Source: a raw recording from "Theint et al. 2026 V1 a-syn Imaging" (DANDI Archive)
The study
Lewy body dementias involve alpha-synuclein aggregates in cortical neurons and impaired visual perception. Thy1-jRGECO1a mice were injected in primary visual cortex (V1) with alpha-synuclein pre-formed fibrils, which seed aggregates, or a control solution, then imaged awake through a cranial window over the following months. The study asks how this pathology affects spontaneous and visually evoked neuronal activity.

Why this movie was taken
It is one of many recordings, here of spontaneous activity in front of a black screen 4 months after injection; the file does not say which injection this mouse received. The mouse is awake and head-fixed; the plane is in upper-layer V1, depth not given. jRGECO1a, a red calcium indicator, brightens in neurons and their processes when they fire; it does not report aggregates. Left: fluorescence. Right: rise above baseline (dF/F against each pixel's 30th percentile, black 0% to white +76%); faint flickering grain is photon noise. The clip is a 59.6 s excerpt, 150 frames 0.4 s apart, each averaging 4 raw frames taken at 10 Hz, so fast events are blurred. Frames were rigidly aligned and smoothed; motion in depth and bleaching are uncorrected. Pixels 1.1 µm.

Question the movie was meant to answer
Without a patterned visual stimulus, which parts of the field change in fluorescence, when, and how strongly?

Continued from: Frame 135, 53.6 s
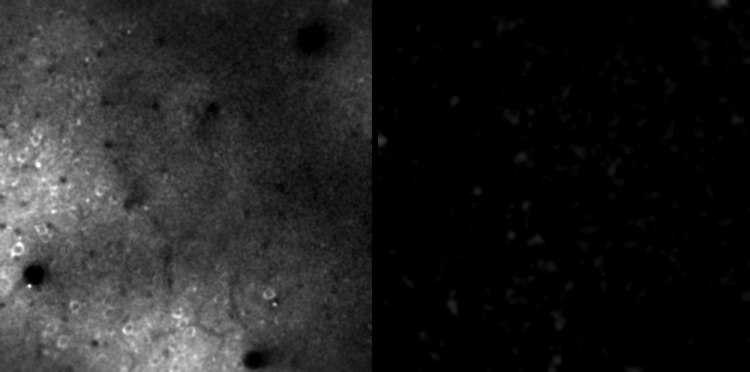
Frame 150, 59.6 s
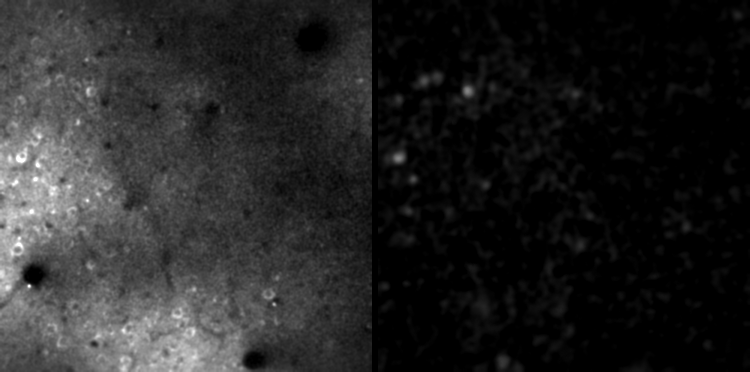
After a second dark sample at 54.0 s, sparse firing resumes and keeps passing among neurons until the clip ends. Two separated somata, one centre-left and one right of centre, rise to about +50% at 56.8 s over weak neuropil. The centre-left cell stays in place as it dims to 57.6 s and lifts again at 58.0 s, when its neighbour, the centre-left soma active at 51.2 s, fires more strongly and an outer upper-left soma joins. Further spikes, more than slow clearance, therefore keep this spot lit until it is only a faint trace at 59.6 s. The right-of-centre cell is almost gone by 57.6 s, when different cells near the centre and in the lower left are up, and these fade by 58.4 s. The lower-margin capillary remains recognisable, so firing explains much of this turnover, though smaller depth shifts could hasten some losses.

An upper-left soma recurs in one place, moderate at 55.6 s, stronger at 57.2 s, weak at 58.4 s and up again at 59.6 s, probably from renewed spiking.

Neuropil rises weakly, in the upper left at 54.4 s and lower and to the right at 57.6 s, perhaps from changing local input. No field-wide burst appears in this stretch, and nothing here reveals which injection the mouse received.

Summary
Pyramidal neurons in V1 admit calcium when they spike, and jRGECO1a reports this as brightening of the soma and nearby processes. Without patterned input, recurrent, thalamic and arousal-related drive probably sustains the firing. The network starts near baseline (0.0 s), then sparse activity passes among changing neurons, some recruited repeatedly and together (4.8, 9.2 s). A lower-left soma bursts with its process and ends with the surrounding neuropil (16.8–17.2 s). Single cells flare at 18.4 and 20.4 s. The strongest episode starts with a centre-left soma at about 21.2 s, joined by two upper-left somata at 22.4 s, and grows into the broadest event of the clip: at 24.8–25.2 s about 25 somata stand above +30% and neuropil rises over the whole field, to 17–18% in the upper left. Volleys follow at 26.0, 26.8 and 27.2 s. Smaller groups are active at 33.6, 39.2, 45.2, 51.2–52.4 and 56.8–58.0 s. The deepest lulls, at 29.6, 46.8 and 54.0 s, dim the whole field by about 8–12%. The tissue shifts in depth at times, clearest near 1.6–2.0, 21–22.4, 43.6 and 46.4 s, with a drift back at 27–28.4 s. Most quick onsets, losses and handovers occur without such a shift and are probably firing and fast clearance.

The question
The movie answers this largely. The strongest changes are in scattered somata, especially upper-left and centre-left, with others in the lower left, near the lower margin and right of centre. Many reach or near the +76% display limit (among them 9.2, 16.8, 18.4, 20.4, 22.4–27.2, 28.8, 33.6, 45.2 and 51.2 s), so their peaks are unknown; the fluorescence puts some above +100%. Neuropil rises are smaller (mean up to about 12%), uneven and only loosely tied to single somata. Where and roughly when is clear. True amplitude, exact order and synchrony are not, because of averaging, the scale limit and some depth movement; blood absorption may deepen the lulls. One recording of unknown injection cannot show an effect of alpha-synuclein.

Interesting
1. A few cells carry much of the strong signal. The inner upper-left soma is active in the same place in many separate episodes (among them 3.6, 9.2, 22.4–26.8, 32.0, 45.2, 52.4 and 59.6 s), and the centre-left soma in several. They may be unusually excitable or strongly connected. I am confident of the recurrence but not of its cause. Tracking cells across sessions, with depth correction and a calcium-insensitive marker, would test it.

2. The active spells at about 22–27 and 44–46 s each begin with a depth shift and are followed, about 2 s and under 1 s after their last strong volley, by a whole-field dimming. A bout of movement or arousal could displace the brain, raise firing and then dilate vessels, whose blood absorbs light [PMC12119086]. This is a guess, since no behaviour is shown. Recording running, face and pupil alongside volumetric imaging and a vessel dye could separate the parts.

3. A tiny, bright point beside the left-hand vessel persists while neuronal somata change, with no matching dF/F signal. It could be indicator trapped in lysosomes, where jRGECO1a is known to accumulate as bright, unresponsive specks [PMC4846379], or autofluorescent lipofuscin in a perivascular cell. Confidence in its identity is low; spectral imaging, or lysosomal and perivascular macrophage markers, would help.

